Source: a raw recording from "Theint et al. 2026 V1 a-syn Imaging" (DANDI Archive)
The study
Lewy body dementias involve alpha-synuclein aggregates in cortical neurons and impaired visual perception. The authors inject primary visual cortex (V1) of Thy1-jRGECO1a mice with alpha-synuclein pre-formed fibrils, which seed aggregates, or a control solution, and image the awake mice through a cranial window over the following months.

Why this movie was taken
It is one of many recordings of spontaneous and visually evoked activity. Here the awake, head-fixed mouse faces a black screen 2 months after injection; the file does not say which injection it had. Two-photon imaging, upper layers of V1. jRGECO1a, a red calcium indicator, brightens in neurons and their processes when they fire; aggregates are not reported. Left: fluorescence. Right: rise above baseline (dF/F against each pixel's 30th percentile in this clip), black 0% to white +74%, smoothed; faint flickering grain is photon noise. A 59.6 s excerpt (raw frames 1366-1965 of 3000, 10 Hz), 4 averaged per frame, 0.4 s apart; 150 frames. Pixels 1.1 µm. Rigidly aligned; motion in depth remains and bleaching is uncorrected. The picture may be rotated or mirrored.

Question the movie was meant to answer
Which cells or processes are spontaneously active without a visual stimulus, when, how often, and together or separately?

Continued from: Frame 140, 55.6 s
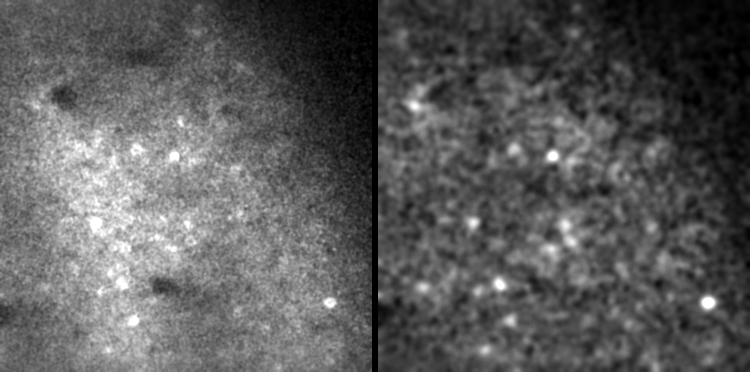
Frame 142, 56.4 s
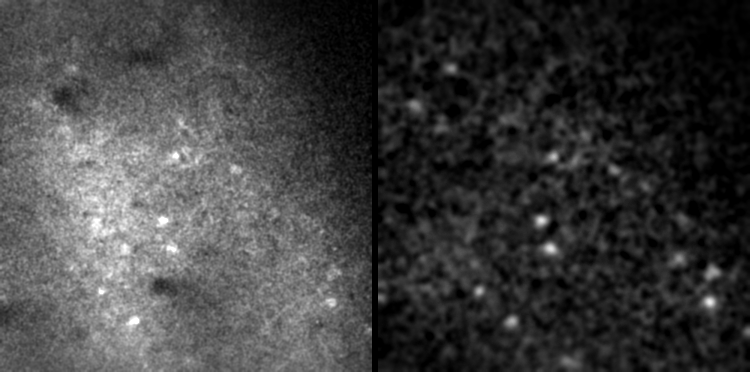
The network's shared upswing winds down in two steps, leaving a few neurons still calcium-loaded over falling neuropil. The field drops from 20% to 16% by 56.0 s and 8% by 56.4 s. The far-margin leader stays at the top of the dF/F scale at 56.0 s and clearly weakens by 56.4 s, as expected if calcium is cleared after a real burst.

Two mid-field neurons about 32 µm apart follow another course. One was already about 60% up at 55.6 s and the other about 35%; both are near 70% at 56.0 s and hold above 50% while neuropil drops, so they probably peaked late in the upswing and outlasted it. A further neuron toward the dim side also peaks at 56.0 s.

The central leader falls from about 70% to 25% at 56.0 s and returns to 40% at 56.4 s at its own site. A neighbour about 20 µm away was already raised at 55.6 s, so the cell did not simply shift sideways onto it. The dip may be a pause between two bursts, but the background pattern matches least well in this frame, so a slight, brief focus change is also possible and I would not count a second burst. The two faint cells appearing near the far-margin neuron are equally uncertain.

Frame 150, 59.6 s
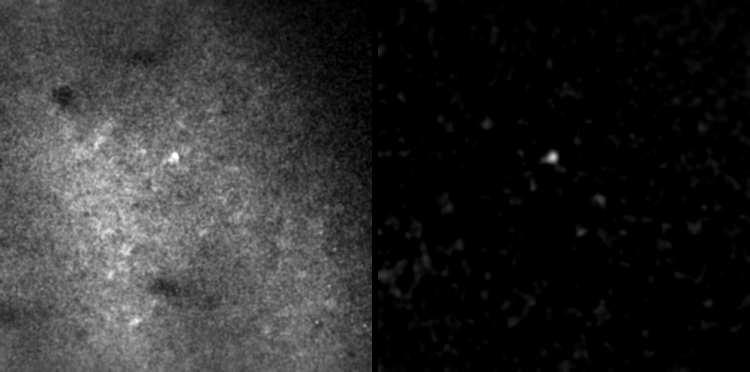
The network sinks into one more deep lull, the quietest of the excerpt, and this time the central neuron stays active almost throughout. The two mid-field neurons, strong at 56.4 s, are almost gone by 56.8 s, as this fast indicator allows once they stop firing. By 57.6-58.0 s neuropil and nearly all somata are at or below baseline, yet the central soma, dimmest at 57.2 s, still stands clearly above its surroundings.

Over three seconds is far too long for decay from one brief burst, so this cell probably kept spiking on local input, and fired harder from 58.8 s, when it reaches over 55%.

At 58.8 s neuropil also partly recovers, to about 7%, and flank spots beside the lower vessel, probably separate somata, rise; the strongest goes from baseline to about 55%. They are weaker at 59.2 s and nearly gone by 59.6 s, while the central neuron stays strong over an almost silent field. Its site has now fired about ten times in the minute, with shared upswings and without them. Across the excerpt, shared upswings alternate with sparse individual firing.

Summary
The local network of excitatory neurons alternates between shared upswings and near-silent lulls, with different small groups firing in each and a few neurons returning often. Neuropil, the summed signal of many dendrites and axons, rises across the field when common input probably arrives, and only some somata turn that input into strong firing. About ten somata were already raised at 0.0 s. The main upswings peaked at 3.6, 12.8, 14.8, 22.4, 26.0, 28.0, 42.4-43.2, 49.6 and 55.6 s, the largest lifting the field by about 21%; weaker ones came at 35.6-36.8 and 40.8 s. Several collapsed within about a second. Deep lulls came near 1.6, 8.0, 16.4, 24.8, 32-33, 38.6, 44-45 and 58 s, with a shallower one at 52 s.

Individual neurons also fired without the crowd. One central soma fired about ten times (0.0, 3.6, 13.2, 22.0-23.6, 24.8, 27.2, 42.4, 49.2, 55.2 and up to 59.6 s), sometimes with an upswing and sometimes, as at 24.8 and 59.6 s, over a silent field. Many other cells lost their signal within 0.4 s, which fits the 0.11-0.18 s half-decay reported for Thy1-jRGECO1a neurons in V1 [PMC6181368]; signals lasting a second or more therefore suggest continued spiking. The pattern of vessels and resting somata stayed stable, so tissue movement probably explains little of this, apart from possible slight focus changes at 50.4 and 56.0 s.

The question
Largely answered for somata. Scattered somata are clearly active without a visual stimulus, and neuropil is active too; individual processes are not resolved well enough to score. Neurons fire together (3.6, 22.4, 43.2, 49.6, 55.6 s) and separately (17.2, 24.8, 29.2, 52.0, 59.6 s), and co-active cells can lie over 100 µm apart. Some combinations repeat: two cells about 40 µm apart fired together at 30.8 and again at 36.8 s.

How often varies greatly. The central cell fired about ten times in the minute and a far-margin cell about eight, a dim-edge cell four times, and many others once or twice. The shared upswings are irregular, 2 to about 15 s apart. Short bursts less than 0.4 s apart would merge, and dF/F tops out at +74%, so these are episode counts, not spike rates. The movie cannot link activity to alpha-synuclein.

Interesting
1. The deep lulls recur about every 6-8 s, with one shallow. This could be an infraslow arousal or recurrent cortical rhythm, or a slow vascular effect on brightness. The rhythm is weak, and two other recordings of this mouse and one of another mouse did not show it clearly, so it may be a passing state. Moderately sure of the spacing here, unsure of the cause. Test: record pupil, running and vessel diameter with a calcium-insensitive second indicator over longer sessions.

2. Neuropil rose one frame before strong somatic firing at 54.8-55.2 s, which could mean that incoming axons and dendrites load calcium before local cells reach threshold. At 49.2 s, however, the central neuron rose first, and over the whole clip neuropil and somata mostly rise in the same frame. Low confidence. Test: faster imaging with axon-targeted and soma-targeted indicators, averaging many upswings.

3. The central neuron is far more active than most. It may be unusually excitable or have strong local input, and its slow declines, for example 13.6-15.2 s, suggest sustained firing. Fairly sure it is one cell, because its soma reappears at the same spot with the same shape. Test: follow it over the full recording and other sessions, then compare its activity with aggregates stained afterwards.

